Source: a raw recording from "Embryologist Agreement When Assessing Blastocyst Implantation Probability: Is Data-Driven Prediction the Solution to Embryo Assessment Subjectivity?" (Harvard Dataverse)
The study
The authors compare how embryologists and a data-driven model grade time-lapse videos of human IVF embryos for implantation probability. There are no treatment or control groups.

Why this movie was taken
It is one of the videos collected for grading, not chosen for any particular event, so it may be uneventful. Its grade and clinical outcome are not given. It shows one living human embryo in a round culture microwell of a time-lapse incubator (EmbryoScope-type, inferred). Grey is label-free transmitted light at a single focal plane, so structures out of focus may be missed; the large ring is the wall of the well. There are 471 frames about 15 min apart (slightly uneven), from 0.5 h to 118.0 h on the instrument's clock; frame 100 = 25.3 h, 200 = 50.3 h, 300 = 75.3 h, 400 = 100.3 h. Clock zero is inferred to be insemination. Insemination method, culture conditions and pixel size are unknown; no stimulus is recorded. Made from a compressed MP4, shrunk to 360 px, corner labels blanked, fixed contrast, no registration. Abrupt whole-field shifts in position, focus or brightness are probably from the instrument or dish handling.

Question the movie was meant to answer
What can be seen of this embryo's development, and when, that an observer could use to grade it?

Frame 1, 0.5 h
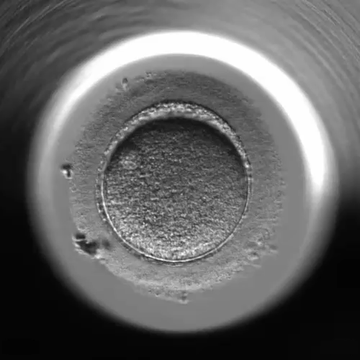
This is a human egg at the start of development, a single cell about 0.1 mm across in life. Around it lies the zona pellucida, the thick glycoprotein coat that protects the embryo until hatching, seen here as the broad, finely textured shell with a few dark remnants, probably cumulus cells, on its outer surface. The egg surface is separated from the zona by the perivitelline space, which is wider on one side and filled with granular material.

Normally, sperm entry triggers calcium oscillations, which release cortical granules, restart meiosis and drive out the second polar body. Two pronuclei then form, and cleavage divides the egg without growth, running on maternal stores until the embryonic genome takes over around the 4- to 8-cell stage. Compaction and a blastocyst, with inner cell mass and trophectoderm, should follow by about day 5. The recording asks which of these steps can be seen, and when, for grading.

At 0.5 h the cell is undivided and round, with evenly granular cytoplasm and no pronuclei, as expected this early. No polar body is clear in this focal plane, so maturity and fertilization cannot yet be judged. The nearly bare zona suggests cumulus was stripped, as before ICSI.

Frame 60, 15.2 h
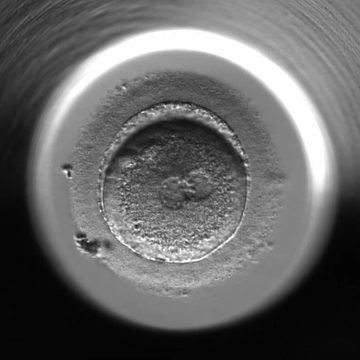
The egg has been fertilized and is now a zygote carrying two pronuclei, normally one maternal and one paternal. They are at most a vague clearing at 8.0 h, distinct side by side near the centre by 10.2 h, and still intact and touching at 15.2 h. In human zygotes, microtubules from the sperm-derived centrosome and dynein bring pronuclei together.

Small nucleolar precursor bodies inside them lie largely along the shared border by 15.2 h. Other work links this clustering to chromatin gathering there, which helps the parental genomes join on one spindle. DNA replication is probably under way but is invisible here.

The cytoplasm has also reorganised: granules withdraw from the cortex from about 8 to 10 h, leaving a clear halo, probably as mitochondria and other organelles move inward along microtubules. One pale patch near the egg surface became two by 5.5 h, possibly the first and second polar bodies seen out of focus, though this plane cannot confirm it.

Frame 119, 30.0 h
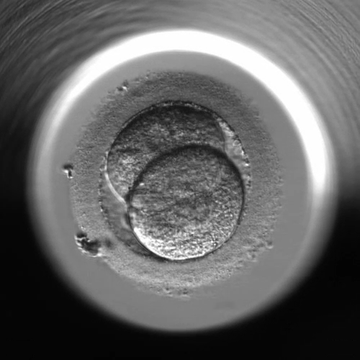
The zygote has gone through its first mitosis and cleaved into two blastomeres. The pronuclei are still visible at 22.2 h and gone at 22.5 h, so their envelopes broke down in that quarter hour, probably as CDK1-cyclin B activity rose and freed the parental chromosomes for spindle assembly. The clear cortical halo starts to fill before then: granules spread back toward the cell edge from about 20 h while the pronuclei are intact, suggesting that the microtubules holding organelles inward were already being rebuilt for mitosis.

The cell lengthens at 25.8 h, is furrowed on both sides at 26.0 h and is two cells at 26.2 h, probably cut by an actomyosin ring. The sisters then slide until one largely overlaps the other. From 27.8 to 28.8 h the nearer one is pinched on one side into a bilobed shape, but by 29.0 to 29.2 h it rounds up whole again. That is a passing cortical distortion, not a second cleavage; brief blastomere movement after the first division is common in other human embryos (PMC6521525).

Each blastomere is roughly four-fifths of the egg's diameter, as expected when one volume is halved without growth. For grading, the timing is ordinary, division looks fairly even and no large fragments show. The nuclei are not clear enough to count.

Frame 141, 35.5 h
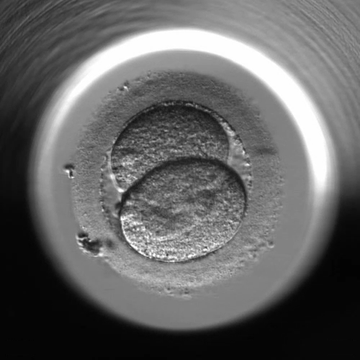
The embryo remains at the two-cell stage, and its blastomeres are probably copying DNA and preparing for the second mitosis, though neither process is visible. Neither cell divides; about 9 h have passed since the first cleavage, which argues against an abnormally rapid direct division. In other human embryos this cycle usually lasts about 10 to 12 h.

The blastomeres instead rearrange inside the zona. The nearer cell is still nearly round at 31.8 h, then becomes oval, about 1.2 times longer than wide by 35.5 h. Its projected area barely changes, so it has changed shape rather than grown. It also slides off its neighbour, exposing more of the farther cell. Relaxing cortical tension, cell adhesion and confinement by the zona could drive this settling. The hours-long pace suits that, but a long axis built up late in the cycle could also prepare or orient the coming division; no furrow has formed, so the two cannot be separated here.

A small dark body beside the cleft could be a polar body or fragment. For grading, the cells remain similar in size, without obvious large fragments; nuclei still cannot be counted.

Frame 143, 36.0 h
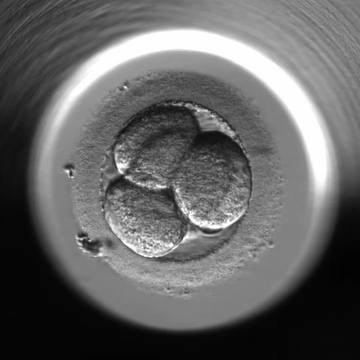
The embryo has entered its second round of cleavage. The nearer blastomere, an undivided oval at 35.5 h, has a deep furrow on both sides by 35.8 h and is two rounded daughters by 36.0 h. An actomyosin ring, positioned by the anaphase spindle, probably drives this symmetric pinching. The cut crosses the cell's long axis, so at least part of the preceding elongation was probably preparation for division, or helped orient the spindle.

Three cells are clear. The farther blastomere, still single and rounded at 35.8 h, has narrowed by 36.0 h and a curved boundary now crosses it. It has therefore probably divided in the same quarter hour, with one daughter overlapping the other along the line of sight, although this plane alone cannot prove the fourth cell yet.

For grading, the two-cell stage lasted just under 10 h, which argues against direct cleavage. The daughters look similar, though one appears somewhat larger in projection, and no large fragments are evident. If the fourth cell is confirmed, the sister divisions are nearly synchronous, usually a favourable sign.

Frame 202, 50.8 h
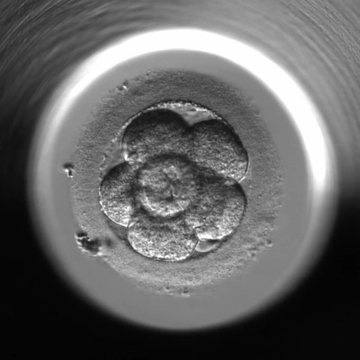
The embryo has spent about 12 h between cleavage rounds and is now well into its third. After 36.0 h the rounded blastomeres settle against one another; four outlines can be made out by about 36.5 h, so the second round gave four cells, with one pair overlapping in depth. No further cut is apparent through 47.5 h, while DNA replication and growth-free preparation for mitosis were probably under way.

The divisions then follow one another rather than coincide. One daughter of the nearer blastomere is indented at 47.8 h and is two cells by 48.0 h; its sister is furrowed at 49.0 h and separated by 49.2 h. From 49.5 to 50.8 h the front cell of the overlapping pair shrinks by roughly a fifth in diameter, about what halving its volume would give, so it has probably divided along the line of sight. At least six cells are visible at 50.8 h, five around a central one, and seven or eight are likely. The creases seen across the central cell may be borders of cells behind it.

For grading, the cycle length is ordinary, and the cells look fairly even. Only a small clear body, a fragment or polar body, sits at a cleft. The embryonic genome normally activates around this stage, but that cannot be seen here.

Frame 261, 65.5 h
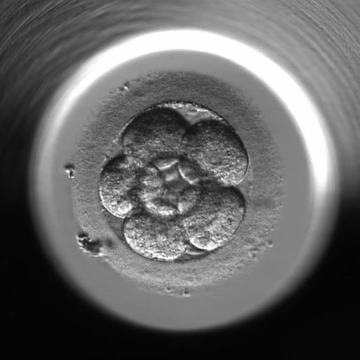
The embryo pauses between cleavage rounds, with its cells rearranging rather than multiplying. The same five outer blastomeres remain around the central outline from 50.8 to 65.5 h and none visibly divides, though hidden cells still prevent an exact count. In other human embryos a long interphase near the eight-cell stage coincides with major embryonic genome activation, so new transcription, DNA replication and checkpoint control may be under way here unseen.

Within the central outline, the creases gradually open from about 53 to 55 h into a clear, four-sided gap bordered by curved cell surfaces. This takes hours, far too slow for a cytokinetic furrow, and supports the earlier reading of borders at another depth, probably seen through the overlying central blastomere. Local loss of contact and cell rounding probably open this space; it is not evidence of a blastocoel.

By 65.5 h several outer cells look rounder and better separated. For grading, the outer cells remain fairly even, with little fragmentation evident and no compaction yet.

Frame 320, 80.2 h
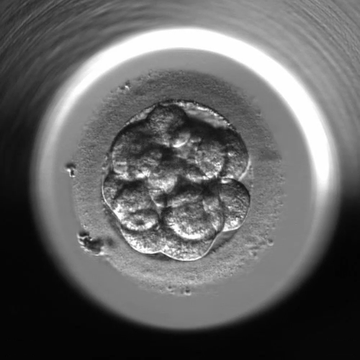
The embryo has ended its long interphase and passed through a fourth round of cleavage. The five outer blastomeres stay undivided through 70.5 h, but by 73.0 h several have been replaced by smaller, overlapping cells. The lowest is still one elongated cell then, and smaller cells occupy its place by 75.2 h. Divisions are therefore clustered within a few hours but not simultaneous, roughly 20 to 25 h after the previous round. At least ten cells are now visible; 12 to 16 is plausible, but overlap prevents a count. The central gap closes as the cells divide and repack, supporting its reading as intercellular space.

From 77.8 to 80.2 h, notches along part of the lower edge become shallower and some upper borders blur. Early compaction may be starting; in human embryos, cortical actomyosin tension drives it and cadherin adhesion holds cells together. Relaxation after mitosis could look similar, and rounded cells with deep clefts remain.

For grading, resumed cleavage is encouraging. Apparent size differences may partly reflect depth, and one small body among the upper cells may be a fragment.

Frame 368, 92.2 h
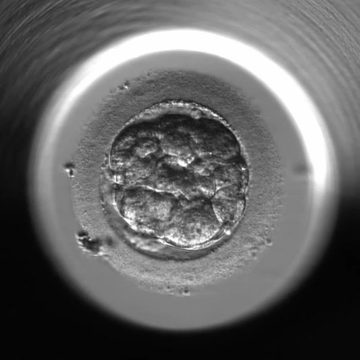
The embryo has compacted into a morula, though not in a single step. The cells flatten against each other from 82.2 h, and by 84.2 h most borders have vanished into a smooth mass that has drawn away from the zona on one side. This supports my earlier suspicion of compaction. In human embryos, cortical actomyosin tension at the outer, cell-free surfaces is thought to do much of this pulling, while E-cadherin holds the contacts.

The mass then loosens in waves. From 85.0 h cells on one flank bulge out, by 86.2 h several stand out as distinct spheres, and they are largely drawn back by 88.2 h. At 89.2 to 89.8 h a single cell on the opposite side pops out almost completely and is taken back by 90.2 h; a neighbour rounds up at 90.8 to 91.2 h and is reabsorbed by about 91.8 h. Staggered, hour-long rounding of individual cells suits a fifth round of mitosis that briefly weakens adhesion, but no furrow is clear, so simple loosening is possible.

By 92.2 h the outline is smooth while sharp internal borders reappear. The small bright central cleft cannot yet be called a blastocoel.

For grading, compaction by about 84 to 90 h is timely and involves nearly all cells; only small bodies, probably fragments, remain at the edge.

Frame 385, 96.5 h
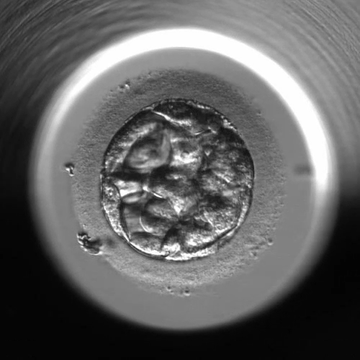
The embryo has begun cavitating and is becoming an early blastocyst. Slits appear between cells on one flank at 93.2 h, the larger is a clear wedge by 93.5 to 93.8 h and a definite pocket by 94.5 h. A second widens below the central cells by 95.0 to 95.8 h, and by 96.5 h clear spaces along that flank are separated by stretched cells or cell bridges. Unlike the gap at 65.5 h, these spaces enlarge as the whole embryo swells: its projected area grows by roughly a third from 92.2 h, nearly filling the perivitelline space. This points to fluid uptake.

In mammalian embryos, outer cells seal with tight junctions and pump sodium inward through Na+/K+-ATPase, and water follows. In mice, many small pockets form and merge into one blastocoel; merging is not clear here. The outer cells beside the cavities are thinning, probably as early trophectoderm under pressure.

For grading, blastulation starts at about 93.5 h, a timely onset. No inner cell mass can be distinguished yet.

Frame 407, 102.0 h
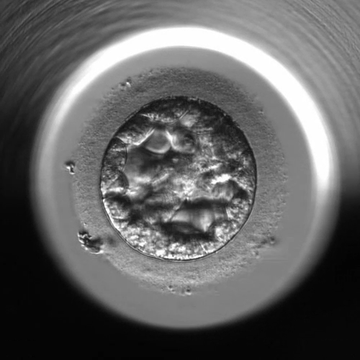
The early blastocyst has gone through a collapse and re-expansion. Its clear cavities along one flank widen to 97.8 h, are remodelled with a slight dip in size near 98.0 h, and persist at 99.5 h. At 99.8 h, a single frame later, they have largely gone and the embryo has drawn away from the zona on that side; by 100.2 h it has lost about 15% of its projected area. Real retraction rules out a focus change alone. So abrupt a loss suggests that fluid escaped through a brief break in the outer-cell seal; in mice, junctions around dividing trophectoderm cells can leak under pressure, though no mitosis is identifiable here.

Recovery is quick: pockets reopen by 100.8 to 101.0 h, the embryo regains its earlier size by 101.5 h, and by 102.0 h it fills the zona with a smoother outline. The seal has evidently recovered, and ion pumping with water inflow probably refills the spaces. The largest now lie partly in new places, which suggests the cells rearranged, but one merged blastocoel is still not evident.

For grading, this collapse is small and reversible. The granular central cells could include future inner cell mass, but this remains unclear, and the zona has not obviously thinned.

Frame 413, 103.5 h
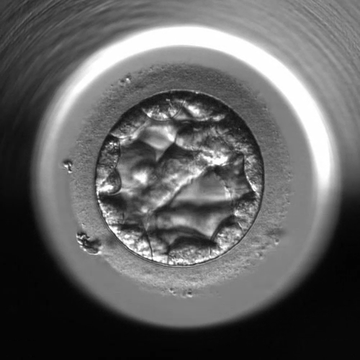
The embryo is now expanding steadily as a blastocyst, with no further collapse. Its projected area rises about 15% between 102.0 and 103.5 h, so fluid is probably entering faster than it leaks, which supports the earlier view that the outer-cell seal recovered.

The cavity beside the lower outer cells grows most. From 102.5 h it spreads along the flank and by 102.8 h it appears to take in a neighbouring pocket, leaving a thin, beaded strand across it, perhaps a stretched cell contact. This is the best evidence so far for merging. A band of cells is pulled straight between this cavity and those on the opposite side, so one blastocoel has not formed, at least in this plane. The band could be a cell bridge or include future inner cell mass.

Outer cells now form a scalloped rim, probably trophectoderm not yet fully flattened. The zona's outer edge also moves outward and the coat thins slightly, suggesting that cavity pressure has begun stretching it. For grading, expansion is progressing, but the inner cell mass remains unclear.

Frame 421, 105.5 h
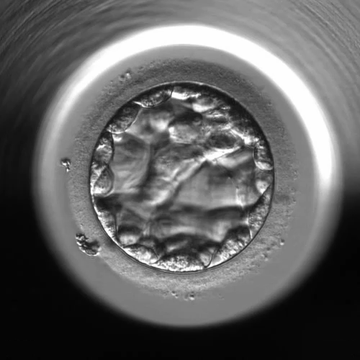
The blastocyst keeps expanding without a pause or collapse. Its projected area rises by nearly a fifth between 103.5 and 105.5 h, which for a sphere means over a quarter more volume, so fluid inflow still outpaces leakage. The zona's inner edge moves outward more than its outer edge and the coat thins by roughly 15%, supporting the earlier view that internal pressure is stretching it.

The outer cells are drawn into a longer, thinner rim. Many are now separate lens-shaped profiles, still bulging into the cavity, as expected of trophectoderm that is being stretched but is not yet flat.

The cell band still divides the cavities, though its end farther from the granular cells blurs after 104.8 h, through loosening or a shift in depth. The beaded strand also persists, so merging there is incomplete. By 105.2 to 105.5 h, rounded cells stand out among the granular cells at the band's other end. These are the best inner cell mass candidates so far, but not a compact, gradable cluster.

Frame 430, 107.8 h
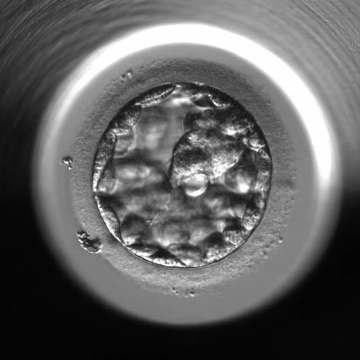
The blastocyst now gathers an inner cell mass. By 106.0 h the cell band no longer spans the cavity sharply, and its cells shorten into a granular cluster against one wall. A small rounded body near the band's former far end is clear at 106.2 h and sits at the cluster's tip by 107.0 h. Released tension, cell adhesion and cortical contraction probably draw these cells together. A fine strand still runs toward the opposite trophectoderm at 107.0 to 107.5 h and is barely visible by 107.8 h. It is probably a stretched remnant of the band, so the cavities are now largely joined as one blastocoel.

Expansion slows, with little growth after 106.5 h. Between 107.5 and 107.8 h the embryo loses about a tenth of its projected area and the zona recoils with it, so fluid probably leaked through the trophectoderm. This looks like another partial collapse.

For grading, the inner cell mass is now a sizeable, fairly cohesive cluster with a lumpy edge, while the trophectoderm has many cells.

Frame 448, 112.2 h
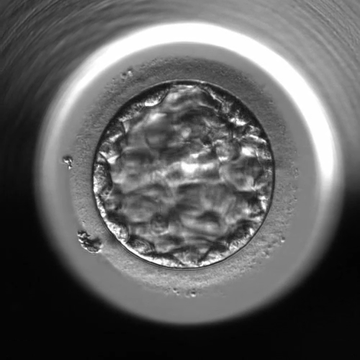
The blastocyst's collapse deepens and partly reverses, then a further contraction follows, while its inner cell mass consolidates and slips out of clear view. The embryo goes on shrinking to 108.2 h, when it is nearly a fifth smaller in projected area than before the collapse, and briefly parts from the zona on one side. It refills slowly, regaining less than half of that loss by 110.5 h. It then loses about a tenth again by 111.2 h and refills faster, passing its 110.5 h size by 112.2 h but not yet its peak of about 107 h. This fits repeated brief trophectoderm leaks, resealing and renewed fluid pumping.

At 108.5 to 109.2 h a rounded cell or pair protrudes from the inner cell mass into the cavity. By 110.8 h it has been drawn back and the cluster is a broader, slanting mass with less distinct cells, probably through adhesion and cortical tension. The cluster loses its sharp edge between 110.8 and 111.5 h, while zona debris stays sharp, so it has probably shifted in depth or flattened; loss of its cells is not shown.

Trophectoderm remains a many-celled, scalloped rim, with probable face-on cells across the cavity. For grading, 110.8 h shows the inner cell mass better than 112.2 h. The zona is unbroken, with no hatching.

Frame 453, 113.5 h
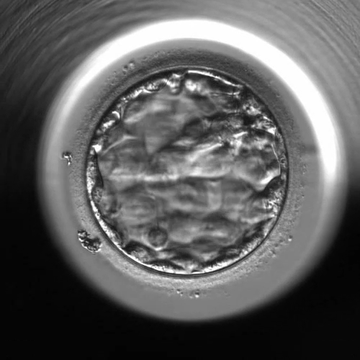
The blastocyst is in its fastest sustained expansion so far, which supports the earlier view that the trophectoderm resealed after the last contraction. Its projected area rises by more than a fifth from 112.2 to 113.5 h, or roughly a third in volume if spherical, in steady steps without collapse. Ion pumping and water inflow probably now far exceed leakage. The zona thins by roughly a quarter and debris on its surface moves outward with it, so internal pressure is stretching the coat.

Many rim trophectoderm cells lengthen and flatten, and broad, angular outlines of probable face-on cells spread across the cavity. A nearly straight line becomes taut across the middle by 113.0 to 113.5 h, perhaps a stretched cell border or strand. A small round body moves outward with the wall, so it is probably attached.

For grading, expansion is strong, but the inner cell mass remains unclear; the slanting granular band toward one wall is its best candidate. No hatching is seen.

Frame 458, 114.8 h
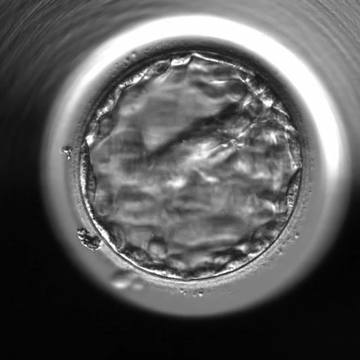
The blastocyst keeps inflating at a similarly fast pace and is becoming a fully expanded blastocyst. Its projected area rises by roughly another fifth, or about a third in volume if spherical, in steady steps without collapse. Fluid pumping still exceeds leakage, so the trophectoderm seal is holding under rising tension. The zona thins by about a third as its inner edge moves outward much more than its outer surface.

Rim trophectoderm cells stretch into thinner, longer profiles. The taut line across the middle fragments from 114.2 h and is gone by 114.8 h, so it was probably a temporary border or strand that slackened, detached or left focus. The slanting granular band acquires a straighter, sharper edge. It is probably inner cell mass seen obliquely, though a stretched trophectoderm fold remains possible.

From 114.2 h, small blurred bodies appear just outside the zona. They may be drifting debris; a protrusion through the zona at another depth cannot be excluded. In this plane the coat is unbroken, so hatching is not shown.

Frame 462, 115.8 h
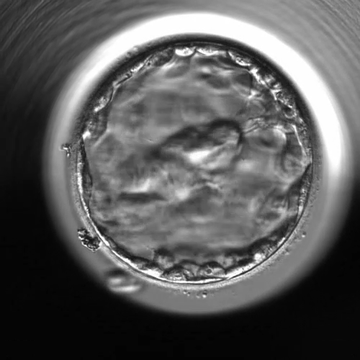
The blastocyst keeps expanding while its probable inner cell mass comes away from the side wall. The slanting granular band still merges with the wall cells at 115.2 h. By 115.5 h that end is blunt, curved and sharply bounded, and by 115.8 h a clear gap separates it from the wall, bridged only by a few fine strands leading to the wall trophectoderm. Wall stretching probably broke weaker contacts there. Similar cytoplasmic strings are seen in many other expanded human blastocysts (PMC10366360). The mass also looks shorter and more oval at 115.8 h; adhesion and cortical tension could draw it in, but a changed optical section would do the same. A discrete mass makes a mere trophectoderm fold less likely, though its main attachment is probably out of this plane.

Projected area rises about an eighth, perhaps a fifth in volume, without collapse, so the trophectoderm seal holds. Several lower rim cells now bulge inward as distinct profiles; rounding or a changed optical section could explain this.

The blurred body outside the zona looks larger, strengthening but not proving possible hatching at another depth.

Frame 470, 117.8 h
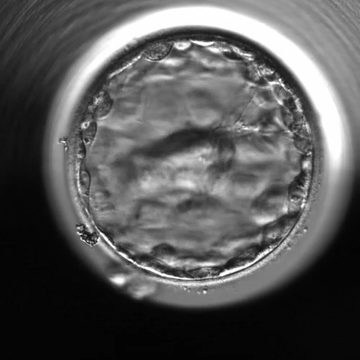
The blastocyst's rapid inflation has levelled off: it gains only a few percent in projected area and does not collapse, so fluid inflow and leakage are probably near balance as the stretched zona resists.

The probable inner cell mass lies as a longer, broader, slanting mass again from 116.0 h. Its blunt end stays clear of the side wall to about 117.2 h and blurs by 117.5 h, so the gap there lasts, whereas the oval shape at 115.8 h was brief or partly optical. The strands to the wall trophectoderm persist, which supports real tethers. By 117.5 to 117.8 h they fan into fine, straight threads, probably under tension.

Several trophectoderm cells on the opposite upper wall change from flat to rounded by 117.5 h, and one on the lower part of the tethered wall bulges inward as a large, rounded profile at 116.5 to 116.8 h. Mitotic rounding or local loss of stretch could explain this; no division is seen.

The blurred material outside the zona lengthens into lobes by 116.5 h, then changes again while staying beside the coat. Hatching trophectoderm blebs at another depth are plausible but unproven. For grading, this is an expanded blastocyst with a many-celled trophectoderm, but its inner cell mass cannot be graded well here.

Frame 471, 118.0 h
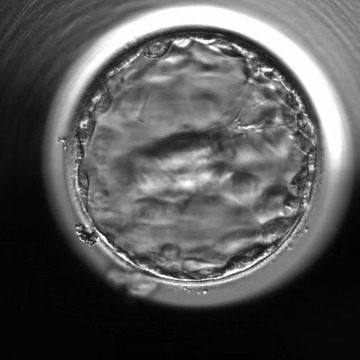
The blastocyst ends the recording nearly at its plateau, widening by only about 2%, mainly where the side wall holding the tethers moves slightly outward. The trophectoderm seal is therefore still holding, with fluid inflow just ahead of, or matching, leakage.

The threads from the probable inner cell mass persist and look sharper and more numerous at 118.0 h, running to a wall where angular trophectoderm borders now form a clearer mesh. This supports real, tensed cell processes, although a small focal shift could sharpen both. One rounded upper-wall cell shows an inner ring, possibly an intact nucleus, which would weaken my suggestion of mitotic rounding for that cell.

The material outside the zona changes shape again but stays beside an unbroken coat, so hatching remains unproven. For grading, this is an expanded day-5 blastocyst with a thin zona and many-celled trophectoderm. Its inner cell mass is still too blurred to score here; implantation potential cannot be read from these frames.

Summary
This human embryo divides its maternal cytoplasm without growth, then uses adhesion, contractility and fluid pumping to build a blastocyst. Two pronuclei are clear by 10.2 h and gone by 22.5 h. The zygote cleaves at 26.0 to 26.2 h; one blastomere is briefly pinched near 28 h and recovers without dividing. The second round at 35.8 to 36.0 h is nearly synchronous and gives four cells. The third runs from 48.0 h, with at least six cells at 50.8 h. A long pause follows, probably spanning major genome activation, then divisions resume at 71 to 72 h.

The cells compact from 82 to 84 h, but cells round out and are drawn back in waves until about 92 h. Cavities open from 93.5 h, probably as outer cells seal and ion pumping draws water in. A collapse at 99.8 h reverses within two hours. A larger one, from 107.5 to 108.2 h, takes nearly a fifth of the projected area and is only partly regained before a third ends near 111.2 h. The cavities have largely joined by 107.8 h, when an inner cell mass cluster is visible. From 112.2 h rapid inflation stretches the trophectoderm and thins the zona, levelling off by 117.8 h. Embryo diameter ends at roughly 1.6 times that of the egg.

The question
The movie answers this partly. An observer can time two pronuclei (10.2 to 22.2 h), their loss (by 22.5 h), two cells (26.2 h), three to four cells (36.0 to 36.5 h), the third round (from 48.0 h), compaction (84 to 90 h), cavitation (from 93.5 h) and expansion (102 to 118 h). These times lie close to, or a little ahead of, the averages for implanting embryos in one clinic (two cells 26.8 h, three cells 36.5 h, blastulation 98.1 h; PMC4074839), which does not predict this embryo's fate. Cleavage looks fairly even, with little fragmentation. The trophectoderm has many cells (112.2 and 118.0 h).

Exact counts beyond six cells, blastomere nuclei and polar bodies are not resolved. The inner cell mass is best judged at 107.8 to 110.8 h and too blurred to score at 118.0 h. Hatching is unproven: blurred material lies outside an apparently unbroken zona. Grade, ploidy and implantation cannot be read here.

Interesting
1. The compacted embryo repeatedly lets cells out and takes them back: several spheres at 86.2 h, one almost extruded at 89.2 to 89.8 h, another at 90.8 to 91.2 h. Staggered mitotic rounding may briefly weaken adhesion. I am confident of the reversals, but not their cause. Imaging chromosomes, E-cadherin and myosin in consented research embryos, through several focal planes, would test this.

2. The blastocyst shrinks and refills repeatedly before its sustained inflation; the first loss happens within one 15-minute step. Dividing trophectoderm may leak until its junctions mature. I am fairly confident of the volume changes, but the leak is a guess. A fluorescent dextran tracer with junction and mitosis markers could locate it; partly inhibiting Na+/K+-ATPase should slow refilling.

3. Fine threads link the probable inner cell mass to wall trophectoderm from about 115.5 h, when its end comes away from that wall, and fan out by 117.8 h. They may be stretched contacts or active processes carrying tension or signals. I am moderately sure they are real tethers. Membrane and actin imaging would show which cells make them, and laser cutting with recoil would test tension.

